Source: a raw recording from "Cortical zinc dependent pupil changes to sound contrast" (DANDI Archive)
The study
Awake head-fixed mice heard background sounds of equal mean level but low or high contrast (narrow or wide spread of sound levels) while the auditory cortex was imaged and the pupil filmed. The authors ask whether contrast changes pupil diameter and whether this depends on zinc released at cortical synapses, using the extracellular zinc chelator ZX1, vehicle, and ZnT3 knockout mice.

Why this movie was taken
It is one trial of many, not chosen for what it shows. Male ZnT3 wild-type mouse AA0323, 41 days old, after ZX1 infusion into the cortex. Two-photon imaging of right auditory cortex, 5 frames/s, 170 frames, 0 to 33.8 s. GCaMP6f (CaMKII promoter, mainly excitatory neurons) brightens as calcium rises with firing. Left: fluorescence. Right: dF/F against each pixel's 25th percentile, -15.5% (black) to +67.8% (white); field-wide mottling there can be depth shift, not firing. No sound 0-4 s; random chords at low contrast (50-60 dB) 4-14 s, high contrast (40-70 dB) 14-24 s; then no sound. Authors' motion-corrected copy, smoothed over three frames; bleaching uncorrected. Scale not recorded; eye not shown.

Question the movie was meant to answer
After zinc chelation, does activity in auditory cortex change with the sound or its contrast, and if so when and in which parts of the field?

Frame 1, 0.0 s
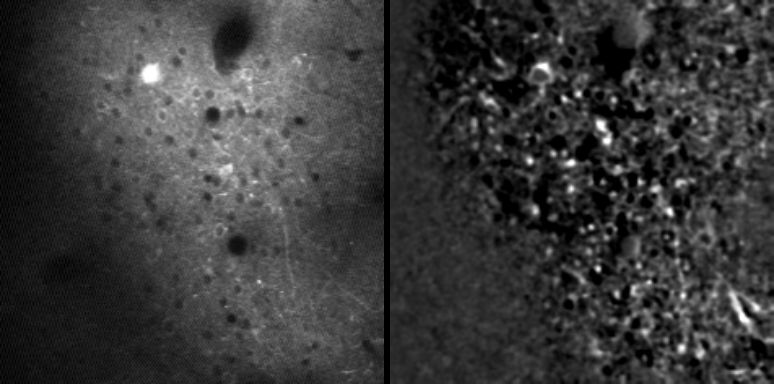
This is a living network of excitatory neurons in auditory cortex, probably in the superficial layers. Neurons with indicator in the cytoplasm and little in the nucleus appear as rings, set in a haze of dendrites and axons. Small dark discs are probably unlabelled cells or nuclei, and the large dark ovals are probably blood vessels that supply the tissue and block light. When these neurons fire, calcium enters and GCaMP6f brightens within a fraction of a second, then fades more slowly.

In other work, many cortical glutamatergic terminals load zinc into vesicles through ZnT3 and release it with glutamate, where it restrains NMDA receptors and shapes sound responses and their gain. ZX1 should be removing that extracellular zinc here, so the trial asks how the network follows sound, then wider contrast, without it.

No sound is playing, so any firing now is spontaneous. Bright spots in dF/F might include active cells, but light and dark cell-sized patches, and dark areas around vessels, fill the expressing region together, which fits a slightly different depth better than widespread firing. One cell is filled solid with indicator, perhaps overexpressing it; its dF/F rim around a grey centre fits displacement or saturation, so it is a poor activity gauge. The dim flank would reveal little either way.

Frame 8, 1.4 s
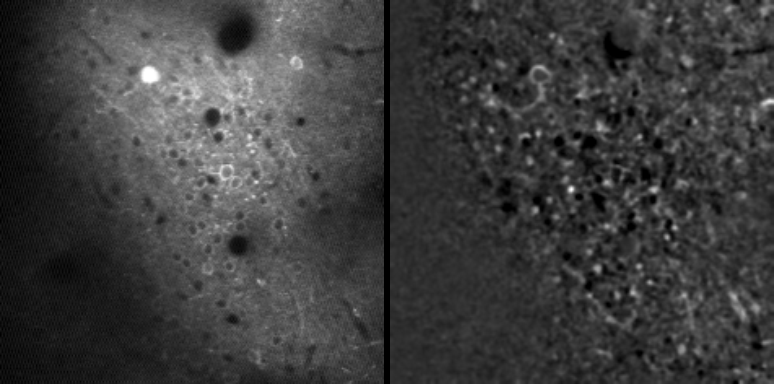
The cortex is shifting in depth relative to the imaging plane, most likely because the awake mouse or its brain moved, and little of this change looks like firing. For the first second the plane cuts much the same cells. By 1.4 s the large vessel's profile has gone from elongated to round, and a different set of ring-shaped neurons lies in focus around the centre of the field.

The cell-sized light and dark patches in dF/F fade together between 1.0 and 1.4 s, as expected if the tissue is returning toward its usual depth. Unrelated neurons would rarely fall silent in such unison, so this strengthens the earlier reading. The central neurons now sharply ringed show only weak dF/F, so they are probably just back in plane.

A thin neurite to the right of centre brightens around 0.8 s, when the mottling is strong, then fades. It could be a calcium transient, but a dendrite passing through focus explains it as well. No clear spontaneous firing can be separated from movement in this silent period.

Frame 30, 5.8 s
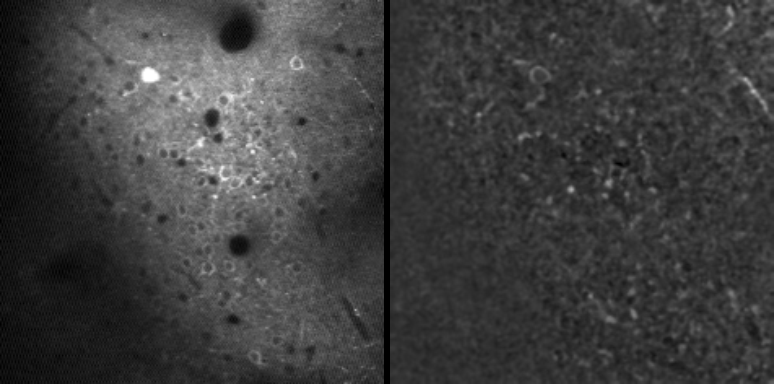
The cortex shifts in depth again, then steadies, and several candidates for firing appear around sound onset. Around 2.2 s the large vessel's profile lengthens and cell-sized mottling surges, then both subside. At 3.6–3.8 s the solidly filled cell's rim brightens together with a stalk and branches that seem to belong to it, and the isolated ringed neuron near the large vessel brightens too. Both fade over the next second, while the profiles around them stay in place. Spontaneous calcium rises, spreading through soma and dendrites in the filled cell, are the best explanation. Its grey centre now looks more like saturation, and its processes make it a better activity gauge than I first said.

Low-contrast chords start at 4 s, yet no population-wide rise follows; fluorescence falls about 4% by 5.4 s. One ringed neuron near the right edge does brighten, from 4.0 s to a peak at 4.4 s, and is nearly back by 5.4 s. A thin, beaded neurite at that edge brightens from about 4.4 s and is still bright at 5.8 s. With anatomy there steady, both probably carry calcium, but one onset cannot show that sound caused it. Without a vehicle comparison, none of this can be assigned to zinc removal.

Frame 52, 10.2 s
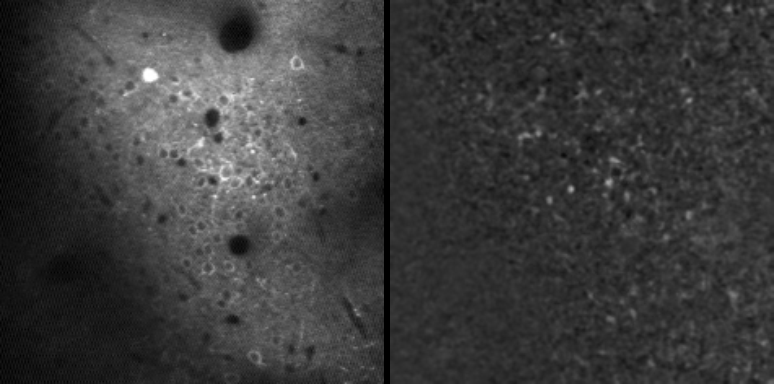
The cortex now holds nearly still, and under low-contrast chords its excitatory neurons show no shared rise. Vessel outlines and ringed cells stay put, so a broad response should have been easier to see; any firing is sparse or too small to detect here.

The beaded neurite at the right edge stays bright to about 6.4 s, is still partly bright at 7.2 s and has nearly vanished by 8.0–8.8 s. With the tissue this steady, a calcium rise lasting about 3 s is likely. It outlasts a typical single GCaMP6f transient, so repeated spikes are possible, as is slow drift out of focus. The ringed neuron farther down that edge, which brightened at 4.4 s, brightens again at 7.8–8.6 s, with its ring visible in fluorescence, and is down by 9.0 s. Its neighbours do not change, which fits a brief burst. Two such events at different times in continuous sound do not show tuning.

The small central spots and short bent process persist with little consistent trend, probably because this plane suits them better than their baseline frames did. The solid cell's rim has mostly faded.

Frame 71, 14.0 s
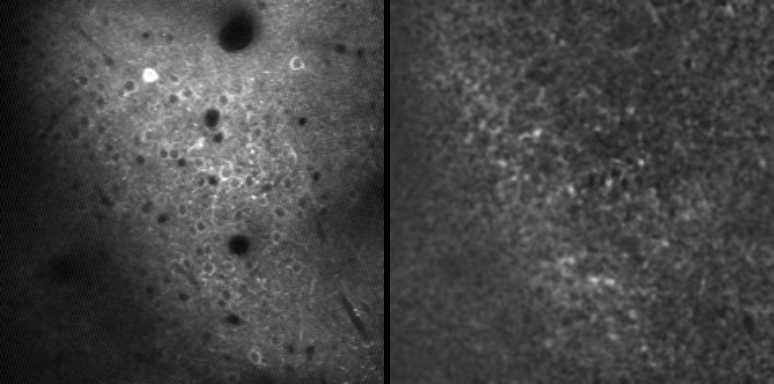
The excitatory population stays quiet through the last seconds of low-contrast chords, then signal rises across part of the network as high contrast begins. To 13.4 s, only small spots and short processes flicker around the centre, giving no sign of a building response.

The new rise differs from the earlier mottling: a diffuse glow covers the neuropil along the flank away from the beaded neurite, with brighter cell-sized spots below the lower vessel. By 14.0 s the flank is about 11% brighter than at 13.4 s, and the bright centre only about 4%. Shared synaptic input filling many fine dendrites and axons with calcium could produce this. The central and right-hand profiles stay in place, so a large depth shift is unlikely; the flank's own texture changes slightly, and a small local displacement could contribute.

Timing argues against a simple contrast response. Over half of that rise is already present at 13.8 s, more than smoothing would carry back from an abrupt start at 14.0 s, and GCaMP6f follows firing with a delay. The activity probably began at the switch or just before it, so wider level swings drive it only if the sound clock is off by a frame or so; a spontaneous event or a change of state is as plausible.

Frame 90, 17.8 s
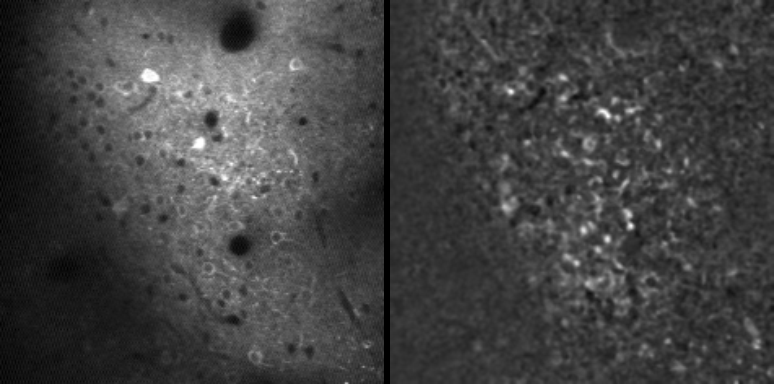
The neuropil glow outlasts the switch to high contrast by more than a second, then the cortex drifts to another depth, so most of the later strengthening pattern is probably displaced anatomy rather than recruited neurons. The glow along the dim flank stays near its peak to about 15.0 s and fades by 16.0 s. During it, a star-shaped, cell-sized patch between the centre and the right edge brightens to about 40% dF/F at 14.8–15.0 s and is gone by 15.8 s. Nearby profiles are then still in place, so this is a good candidate for a local calcium rise in one neuron and its processes.

From 15.2 s the central ringed neuron drops out of view while a second solidly filled cell, faint before, strengthens. By 17.8 s a curved vessel segment enters beside the first filled cell, and its dark course is copied in dF/F. The bright arcs and rings emerge together and persist, as cell edges newly in focus would.

The glow returns on the flank at 16.4–16.8 s, dips at 17.0 s and returns more weakly at 17.4 s, although cell outlines change little; shared synaptic input could explain it. A blurred cell on that flank rises as the depth changes and then fluctuates repeatedly, so it need not be bursting. Between glows the flank stays above its low-contrast level, but the new depth may account for part of that.

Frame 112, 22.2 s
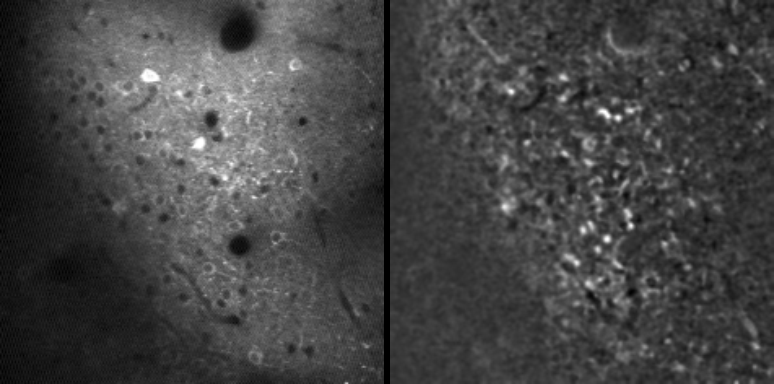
The cortex drifts partway back toward its usual depth and then away again during high-contrast chords, and a further glow of the neuropil comes between the two. The central arcs and spots fade to 20.0 s, then return in the same places by 21.4–22.2 s. The curved vessel beside the first filled cell loses and regains its dark course in dF/F along with them, and bright crescents form on the same side of the two large vessels. Displaced vessel walls and neurites explain this better than neurons firing again together; a change in vessel calibre is possible but less likely.

The blurred flank cell dims and brightens partly with this pattern, so focus probably contributes to its signal. The glow is a better candidate for activity: from 20.2 to 20.6 s the flank brightens by about 4% while profiles still hold their places, and it stays near that level to 22.2 s as the wider pattern strengthens. A soft patch below the lower vessel, where spots also brightened at 14.0 s, leads it at 20.4–20.8 s and weakens from 21.0–21.4 s. This could be recurring local calcium, but its timing ties it neither to contrast nor to zinc removal.

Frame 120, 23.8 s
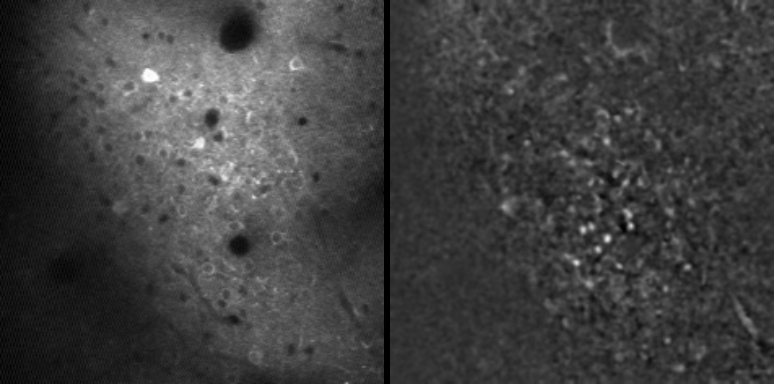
The neuropil probably takes up calcium briefly near the end of the high-contrast chords, before the cortex moves again. From 22.4 s a diffuse glow grows around and below the lower vessel and along the dim flank, is strong at 22.8–23.0 s, when the flank is about 6% brighter than at 22.2 s, and recedes by 23.2–23.6 s. Rings and vessels stay in place meanwhile, so shared synaptic input filling fine processes is a better explanation than displacement, though a small depth change could contribute. The glow comes nearly 9 s into high contrast, so the contrast switch itself is an unlikely trigger.

The blurred flank cell is bright at 23.0–23.2 s and then dims, but it was as bright at 21.8 s, so this does not stand out as a burst.

The tissue holds its displaced position through 23.6 s. At 23.8 s the arcs weaken and the second filled cell dims together, about as much as smoothing would borrow from a sudden jump in the next frame. This is therefore not a gradual return to the usual depth, nor neurons falling silent before sound offset.

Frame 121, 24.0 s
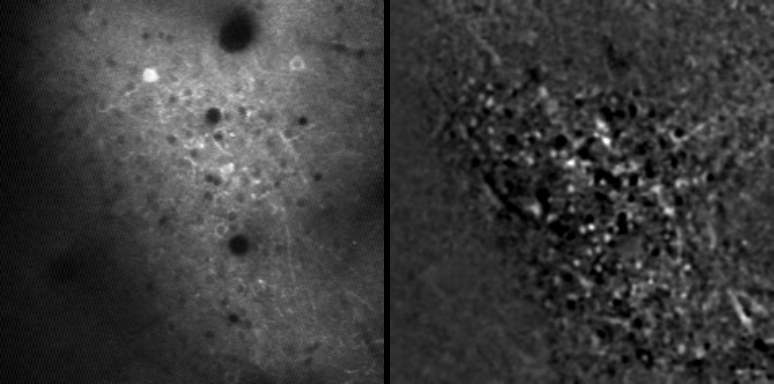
The cortex lurches to a new depth just as the chords stop, so the sudden contrast across the network is mostly displaced tissue and not an offset response. Within 0.2 s, sharp cell-sized dark discs and bright spots fill the expressing region, while the flank loses brightness. The same discs appear in fluorescence, so they are probably unlabelled profiles or nuclei now in focus; falling calcium would not rearrange anatomy. The second filled cell vanishes, many rings below the centre are lost and branching processes come into view. High-contrast drifts had strengthened that cell, so the tissue has probably gone past its usual depth to the other side.

Auditory cortex can fire at sound offset, but any such response would be buried here. Allowing for the smoothing, the jump belongs to the image that begins at 24.0 s, so the mouse may have moved as sound ended; which came first within that 0.2 s cannot be told.

A long thin neurite right of centre appears with the mottling, much as at 0.8 s, favouring focus for that event.

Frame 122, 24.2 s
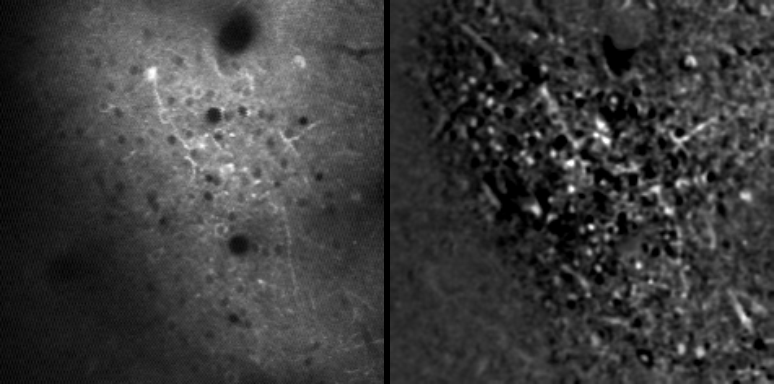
The cortex is still displaced just after the chords stop, so the strengthening pattern is more of the same displacement rather than neurons joining an offset response. Most dark discs and bright spots keep their places and simply gain contrast, and a dark crescent forms along the large vessel's lower edge. Smoothing may spread one abrupt jump over these frames.

The anatomy shows this most clearly. The isolated ringed neuron becomes a filled disc, as when the plane leaves its nucleus and cuts only cytoplasm. The first filled cell shrinks to a small bright remnant, while a long process, probably its dendrite, runs from it toward the central branches, in fluorescence and dF/F alike. Calcium could add brightness, but would not shrink a soma.

The ringed neuron near the right edge, which brightened during low-contrast chords, also brightens now. It could be firing after sound offset, but with every profile around it changing, focus explains it as well.

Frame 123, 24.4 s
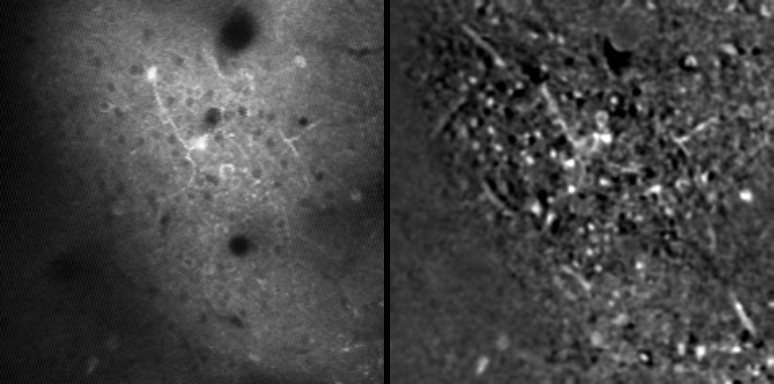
The cortex is now moving off the extreme it reached just after the chords stopped, so this change again reflects anatomy more than firing. Below the centre, many of the dark discs blur away within 0.2 s and the mottling calms, while the upper network stays patchy. That uneven change suggests a tilt or a different partial return in each region, perhaps exaggerated by frame blending. The thin neurite right of centre fades too, supporting focus as its cause.

A bright, solid soma appears at the central end of the long process, probably the second filled cell re-entering the plane. The process may therefore be this cell's dendrite, and I assigned it to the first filled cell too confidently.

On the dim flank near the lower edge, an elongated, cell-sized profile brightens in both views. It could be a neuron firing after sound offset, but the motion makes focus equally plausible. No population-wide offset response can be separated.

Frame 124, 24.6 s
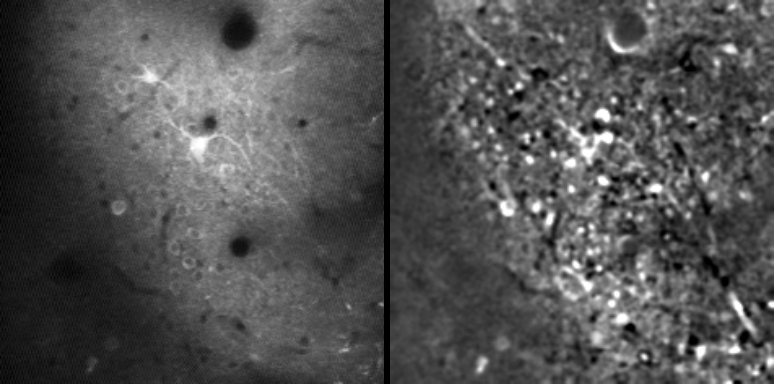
The cortex has swung through its usual depth and out the other side, so this sharp new pattern is again mostly neurons changing plane, not a delayed offset response. The large vessel's dark lower crescent has become a bright one within 0.2 s, and the isolated ringed neuron beside it has disappeared. Rings with dark nuclei come into focus below the centre and on the dim flank. The flank ring lies exactly where the blurred flank cell sat during high-contrast chords, so that cell was probably this neuron just out of focus, and its earlier brightness need not have been firing.

The whole field also brightens abruptly, by about 10% overall and nearly 20% on the flank, more than in any earlier glow. Because it arrives with the change of plane, brighter tissue entering focus is the simplest cause, though widespread firing with a movement could be hidden in it.

The second filled cell now shows a tapered soma with several dendrites, probably a pyramidal neuron. Its continuity with the long process supports the process being its own dendrite, while the first filled cell regains a soma and short branches. The elongated profile near the lower edge brightens with everything else, so it does not stand apart as a firing neuron.

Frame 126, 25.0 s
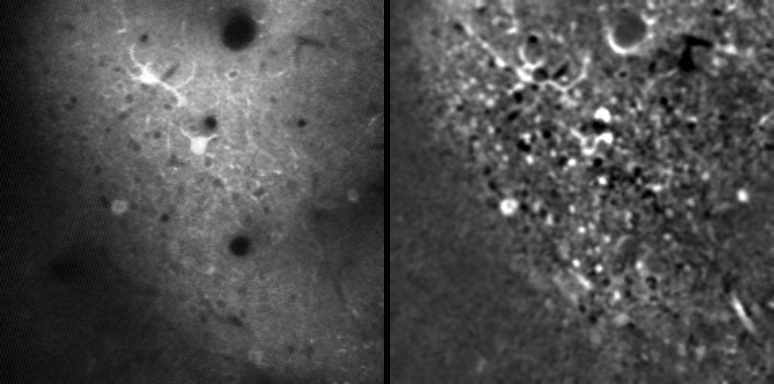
The cortex keeps moving through depth in the first second of silence, and the neurons that brighten are mostly entering the plane rather than firing after the sound. Overall fluorescence peaks at 24.8 s, about 16% above its median, and is already falling by 25.0 s. This is the largest brightening of the trial so far and it comes with anatomy not seen at any other time, so a shared calcium rise can be neither shown nor excluded.

By 25.0 s the first filled cell has gained a fuller soma and several curved dendrites in both views, while the second loses its tapered base and most of its long branches. Rings below the centre disappear and the lower mottling calms, so different regions again change unequally. A stout dendrite now leaves the first filled cell toward the second but ends short of it. The long process I gave to the second cell is therefore probably overlapping dendrites from both.

The elongated profile near the lower edge fades as its surroundings change plane, so focus again explains it well, though falling calcium is possible. The flank ring stays bright and fills in, and the neuron near the right edge, bright at 24.2–24.4 s and weaker at 24.6–24.8 s, strengthens again. Either could be active, but the motion hides any offset response.

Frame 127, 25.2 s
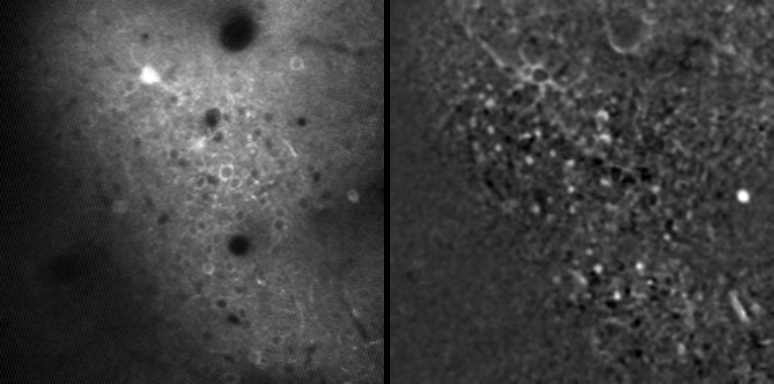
The cortex returns close to its usual depth, and one neuron near the right edge now stands out as possibly firing in the silence. Its ring is clear in fluorescence, and its dF/F strengthens while most of the surrounding pattern collapses, the opposite of what the shared movement does to other cells. It is the neuron that brightened at 4.4 and 8.0 s in steady tissue, so it may be bursting again. It has been bright on and off since 24.2 s, so it could follow the sound's end, the movement, or neither, and better focus could still contribute.

The return to depth shows in the anatomy: the isolated ringed neuron and central rings reappear, the first filled cell becomes a compact soma, and the second almost vanishes with its dendrites. The field-wide brightening ends with it, falling from about 11% to 2% in 0.2 s, as expected if displacement caused most of it. The flank ring I left as possibly active also fades in both views within 0.2 s, so it was most likely passing through focus. The first cell's faint dendritic outline is probably partly carried over by smoothing.

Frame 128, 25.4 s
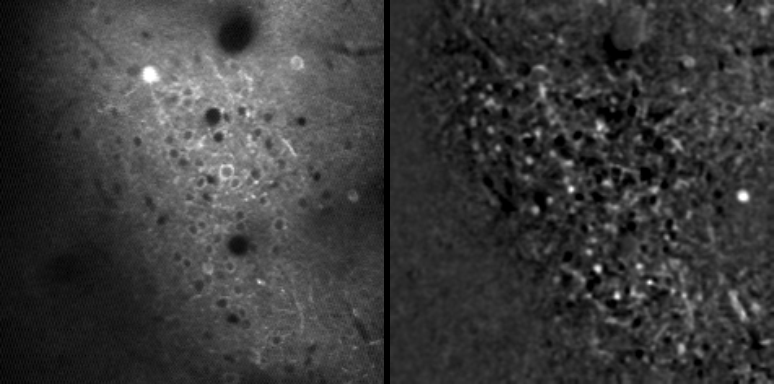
The cortex does not settle at its usual depth but keeps moving, so the dark discs now spreading through the network are unlabelled profiles or nuclei coming into focus, not neurons falling silent. Within 0.2 s they sharpen in both fluorescence and dF/F, the large vessel regains a dark crescent along its lower edge, and the isolated ringed neuron fills in. All three resemble 24.0-24.2 s, so the tissue is probably swinging back toward that first extreme; my 25.2 s "return" was only a passage. Repeated reversal suggests continuing body movement after the chords stop, though the mouse is not shown.

The first filled cell loses its dendritic outline and the second has gone, while a faint stalk reappears toward the centre, again as focus would explain.

The neuron near the right edge keeps its strong dF/F and its ring through this change. That supports a real calcium rise, although tissue there may move less.

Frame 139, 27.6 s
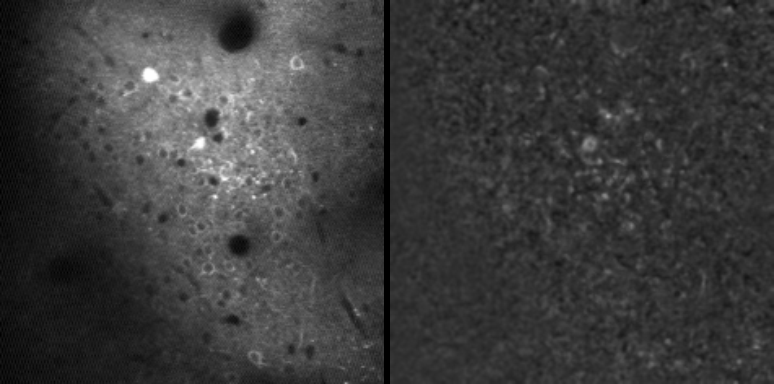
The cortex swings to a displaced depth much like the one it held in the trial's first seconds, stays near it from about 25.8 to 26.4 s, then relaxes to its usual position by 27.6 s, more slowly than the earlier jumps. Overall fluorescence sinks to about 6% below its median at 26.2 s and recovers as the tissue returns, so this dip should not be read as neurons falling silent. The lower network calms by 27.2 s, while the upper centre lags slightly, again suggesting tilt. The anatomy returns too: the isolated neuron changes from a filled disc to an angular ring, and the second filled cell reappears. A bright streak near the lower right flank fades as a dark vessel segment returns to that spot, so it marked displaced tissue, not a firing neurite.

The neuron near the right edge loses its dF/F and its ring together between 25.6 and 26.0 s, while the profiles around it also change. It probably left the plane, so my case for a burst at 25.2–25.4 s is weaker, though calcium could also have fallen.

With dF/F now almost flat, no widespread firing is evident 3.6 s into silence. The second filled cell's faint rim probably reflects slight displacement or saturation.

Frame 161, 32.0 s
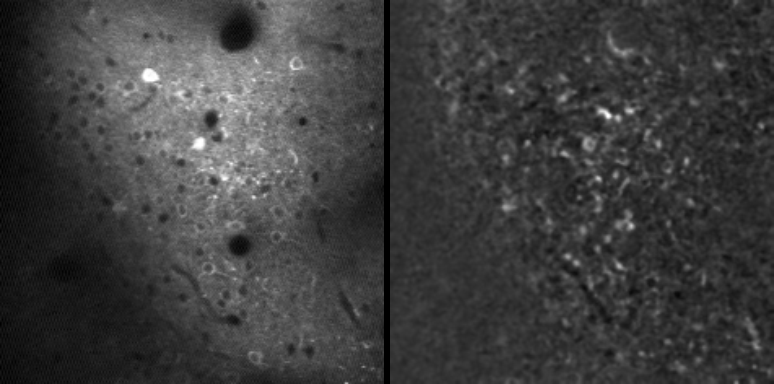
The cortex settles back into what looks like the displaced position it held during high-contrast chords, this time in silence. By 28.4 s the central arcs, the bright crescent on the large vessel and the curved vessel beside the first filled cell have all returned. A second winding vessel segment emerges below the lower vessel, dark in both fluorescence and dF/F. The pattern strengthens to 29.0 s, eases at 29.8 s, and strengthens again by 31.2 s without rearranging, as small depth shifts around one position would produce. Its return without sound strengthens the case that the high-contrast pattern of arcs and rings was anatomy rather than neurons recruited by contrast.

The neuropil glow is a different matter. In this matching position the dim flank stays, on average, about 5% dimmer than it was under high contrast, with only a slight rise near 29.6–30.0 s, so depth alone does not account for that glow.

The neuron near the right edge that brightened at 4.4 and 8.0 s does so again: its ring brightens in dF/F from 30.2 s, peaks at 30.4–30.6 s and is gone by 31.0–31.2 s, while neighbouring structures hold still. A brief spontaneous burst probably explains it. More than 6 s after the chords, it is unlikely to be an offset response. The population shows no shared calcium rise like the earlier glows.

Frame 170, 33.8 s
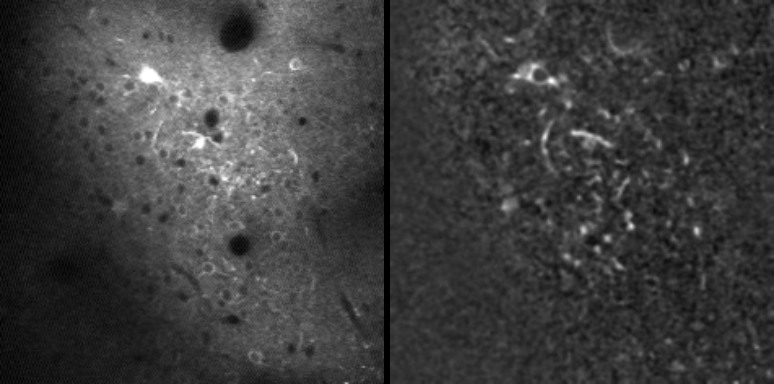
The cortex rocks gently around its displaced position until, in the last fraction of a second, dendrites of the filled neurons light up. The blurred flank cell brightens at 32.4 and 33.2 s, when the winding vessel's dark course weakens in dF/F, and dims at 32.8 s as that course returns. It probably follows depth in this silent period rather than bursting.

From 33.6 to 33.8 s the first filled cell gains a rim and short branches, while a curved process and another beside the second cell appear in both views. The dark profiles and vessels between these cells hardly move, so a spontaneous burst filling soma and dendrites with calcium is at least as likely as displacement, as at 3.6 s. Two cells changing together and a slight shift in the surroundings keep movement possible, and the trial ends before any decay could decide it.

The trial ends with no clear response to low contrast. The neuropil glows, all under or bordering high contrast, remain the best candidates for shared activity, but movement hides smaller responses and nothing here isolates zinc's role.

